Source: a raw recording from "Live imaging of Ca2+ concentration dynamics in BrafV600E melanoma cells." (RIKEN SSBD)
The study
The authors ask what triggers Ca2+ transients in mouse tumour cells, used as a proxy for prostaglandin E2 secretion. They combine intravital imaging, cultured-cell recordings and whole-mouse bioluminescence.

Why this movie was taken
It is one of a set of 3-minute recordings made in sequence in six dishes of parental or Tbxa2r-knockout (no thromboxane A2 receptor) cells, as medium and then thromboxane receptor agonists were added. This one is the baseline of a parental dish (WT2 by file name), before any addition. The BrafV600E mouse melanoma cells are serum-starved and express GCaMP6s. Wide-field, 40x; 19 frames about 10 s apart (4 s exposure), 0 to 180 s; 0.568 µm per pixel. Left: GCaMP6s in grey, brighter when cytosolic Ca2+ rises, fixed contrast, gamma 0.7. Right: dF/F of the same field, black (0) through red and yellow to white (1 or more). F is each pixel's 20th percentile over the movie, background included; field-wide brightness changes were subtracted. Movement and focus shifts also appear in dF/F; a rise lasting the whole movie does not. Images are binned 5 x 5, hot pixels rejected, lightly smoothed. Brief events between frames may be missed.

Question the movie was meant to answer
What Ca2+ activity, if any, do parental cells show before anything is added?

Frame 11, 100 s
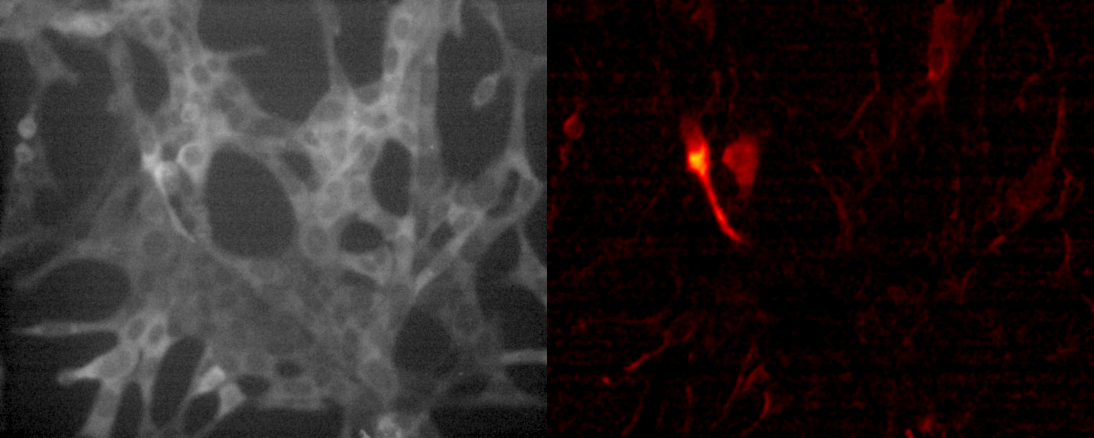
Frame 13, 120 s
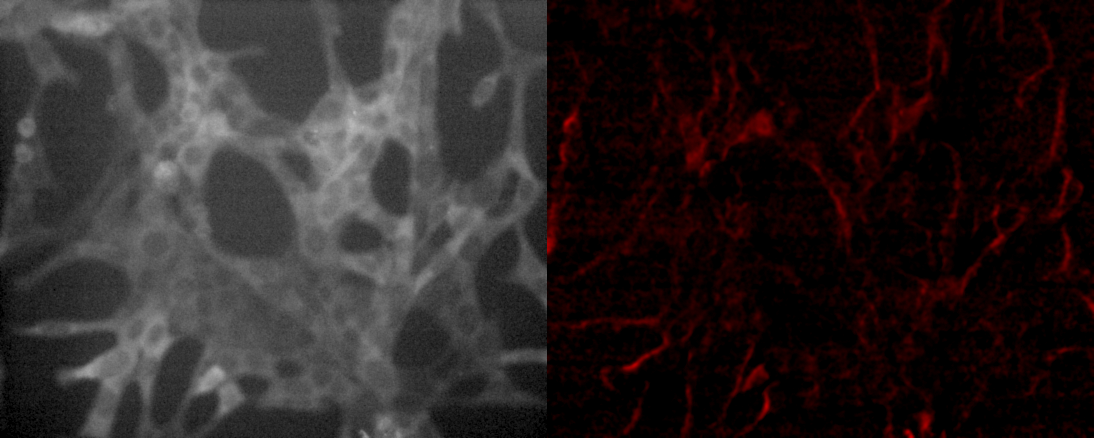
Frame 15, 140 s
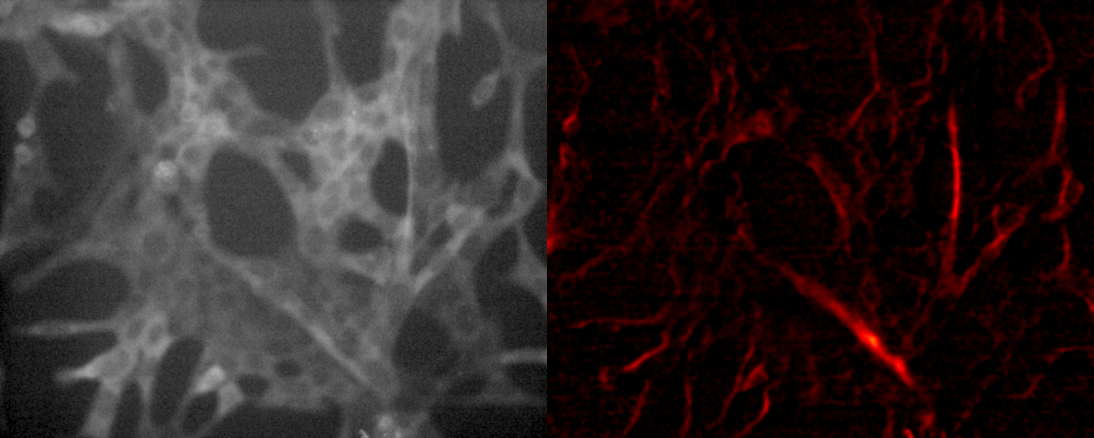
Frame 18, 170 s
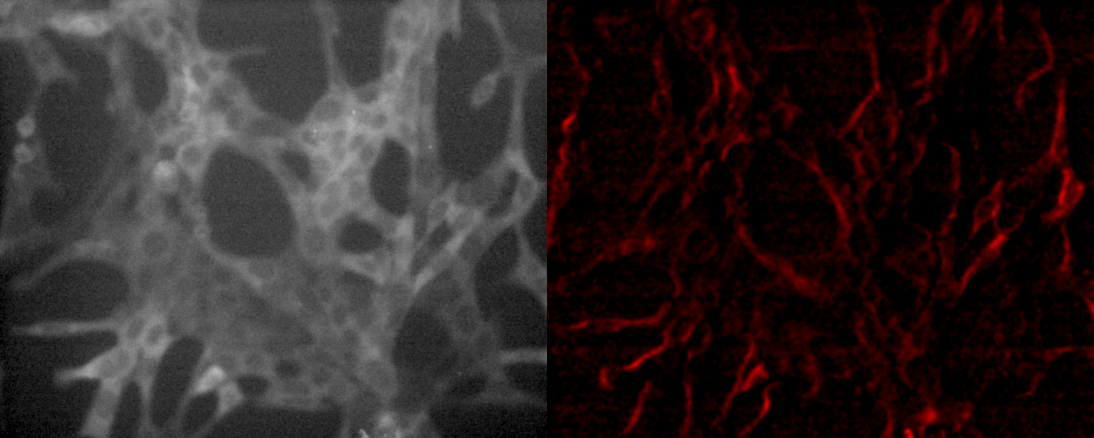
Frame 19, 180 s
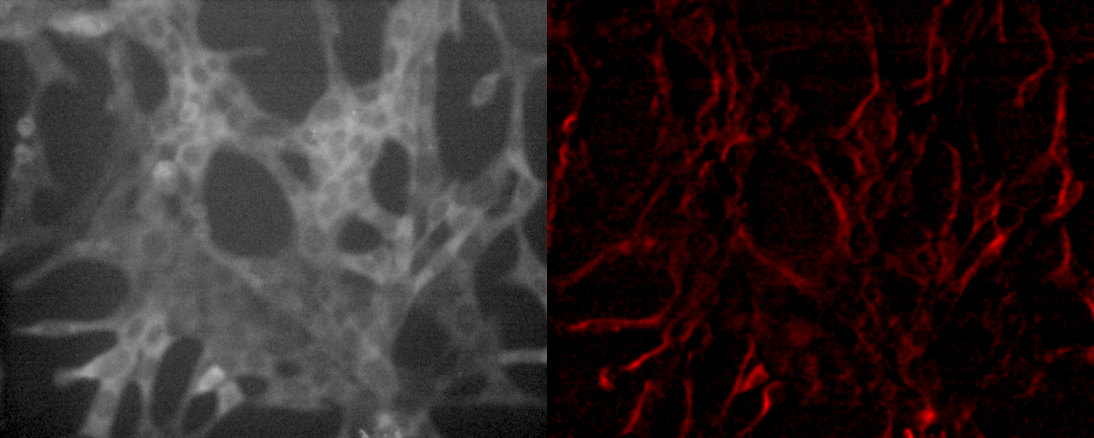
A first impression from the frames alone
The diagonal-cell wave weakens and moves slowly, so it may not be fully regenerative. In the frames, dF/F starts strongest at the end far from the gap (130 s). Its peak then shifts toward the gap at 140 and 150 s and becomes weaker at each step, with only a faint remnant by 160-170 s. By eye the peak moves roughly 15-30 µm per 10 s, slower than the front speed given in the notes. Established: a self-regenerating store-release wave usually keeps its amplitude, and many such waves run at tens of µm/s. Inference: this may be a local release or entry event at one tip, spreading with partial amplification through a cell with low excitability. That would mean local signals can be confined to part of a cell. Alternatives are a thicker or more overlapped gap-side end diluting dF/F, or two cells aligned end to end. Drift outlines also contaminate the gap-side end from about 160 s.

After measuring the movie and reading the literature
Calcium rise travels along cell, dimming once midway
In one event, a spontaneous calcium rise began at one end of a long thin melanoma cell and spread about 90 micrometres in roughly 20 seconds; its brightness dropped once, by about 40%, near the middle and then held, and these images cannot say whether this was one cell or two.

What cannot be settled comes first. These data hold no membrane label, no fast frames and no drug test, so whether the streak is one cell or two, and whether stores or entry drive it, stay untested. This is one event; none like it was found in four other baseline or medium movies, by a screen that broke the known event into two pieces.

What is seen: before any addition, a thin diagonal cell below the central gap lit at its far end at 130 s, and the brightness then ran toward the gap. The signal is about 20 times the quiet-frame noise, shifted control lines lack it, and drift is too small to make it. Averaging and the 20th-percentile baseline did not create it, because it is present in raw frames and in simple frame differences. The 4-s exposure every 10 s does limit the timing.

The first reader saw a peak weakening at each step. It does not: peaks are 0.155, 0.154, 0.081 and 0.056 at 130 to 160 s. Integrated across the width, maxima form two flat levels, about 1.2 and then 0.7, with one step near 50 um from the tip. A step fits better than smooth decay (213 against 266, same parameter count) and much better than constant amplitude (444). Passive spread of Ca2+ fails. So a tip signal simply fading along the cell is poorly supported, and some active relay or fast messenger is needed.

A single clean wave is not the whole story either. The main edge moved about 47 um in one frame interval, near 4.7 um/s, but the gap-side half was already slightly raised at 130 s, by 0.14 to 0.26, where quiet frames never exceeded 0.16. Every single-front model misses this. Two units, each with its own wave, fit slightly better after a parameter penalty (BIC 99 against 106). A freely diffusing messenger with D of about 230-320 um2/s, near values usually given for IP3 (established knowledge), fits only moderately. In the same field minutes later, I-BOP lit separate cells on and beside this line, so a join is plausible. Thickness, overlap or focus could also make the step; another spindle here is strongly uneven along its length.

The nearest paper opened describes abortive and propagating waves, citing 5-14 um/s in eggs and 15-40 um/s in other cells. The probable source paper could not be read. I judge a single relayed wave 45%, two cells or domains 35%. Filming at 1 frame/s or faster with a membrane label would separate them; IP3-receptor block would test the mechanism.

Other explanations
1. Two cells, or two domains starting separately. For: sharp step at one place; early rise in the far half; best BIC, by a small margin; separate I-BOP-lit cells lie on and beside this line in the same field minutes later. Against: the streak looks continuous at 140 s; the I-BOP cells do not match its outline; two units that each rise all at once fit badly (336), so movement within the halves is needed. 35%. 

2. Tip event with smooth decrement (first reader). For: the far half reaches about 60% of the near half; exponential decay beats constant amplitude (266 vs 444). Against: flat within each half; step beats decay. 10%. 

3. IP3 or another fast messenger spreading from the tip. For: with D free (about 230-320 um2/s) chi2 falls to 256-263 on 42 points, and a fast messenger could explain the early far rise. Against: still worse than the step wave on the same points (173). Not excluded; it is a mechanism that could underlie the main reading. 

4. Geometry, overlap or focal depth lowers dF in the far half. For: crowded sheet; transverse width there is more variable and often larger (5-8 vs 5-6 um); in another spindle of this movie dF along one cell is far from uniform. Cannot be tested with these data. 

5. 10-s sampling hides constant amplitude. Against: modelled with the 4-s exposure, chi2 444. Unlikely alone. 

6. Drift or focus. Too small for the main streak; likely for the late 90-140 um residue.

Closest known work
Nearest opened: PMC4300085, a model of abortive and propagating IP3-receptor waves. Its introduction cites abortive waves in Xenopus oocytes and speeds of 5-14 um/s in activating eggs and 15-40 um/s in other cells. Same: waves that cross a cell or die out. Different: model and oocytes; here a single spontaneous event in a melanoma culture, ~4.7 um/s, with a step and a second level. 

PMC10945702 (passages opened): Ca2+ transients in single MDCK cells trigger PGE2 discharge; mentions frequent transients in melanoma tissue. No within-cell wave in the passages read. 

PMC10714580 (opened): no matching passage. 

PMC10791787 (not opened; abstract): microglial processes show more transients than somata. PMC4991353 (not opened): review of store-operated entry in melanoma. 

Left as new: at most one example of an uneven wave in this cell line.

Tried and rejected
I-BOP movie of the same dish as a maximal-response normaliser: other cells lit, with different outlines. Speed from peak position: peaks sit at fixed spots. Constant amplitude with coarse sampling. Passive Ca2+ diffusion. Two units each rising all at once. A single clean front as a complete account: misses the far-half rise at 130 s. The vertical process at 140 s as a comparison: essentially one frame, no speed. Runs that gave nothing or broke were redone.

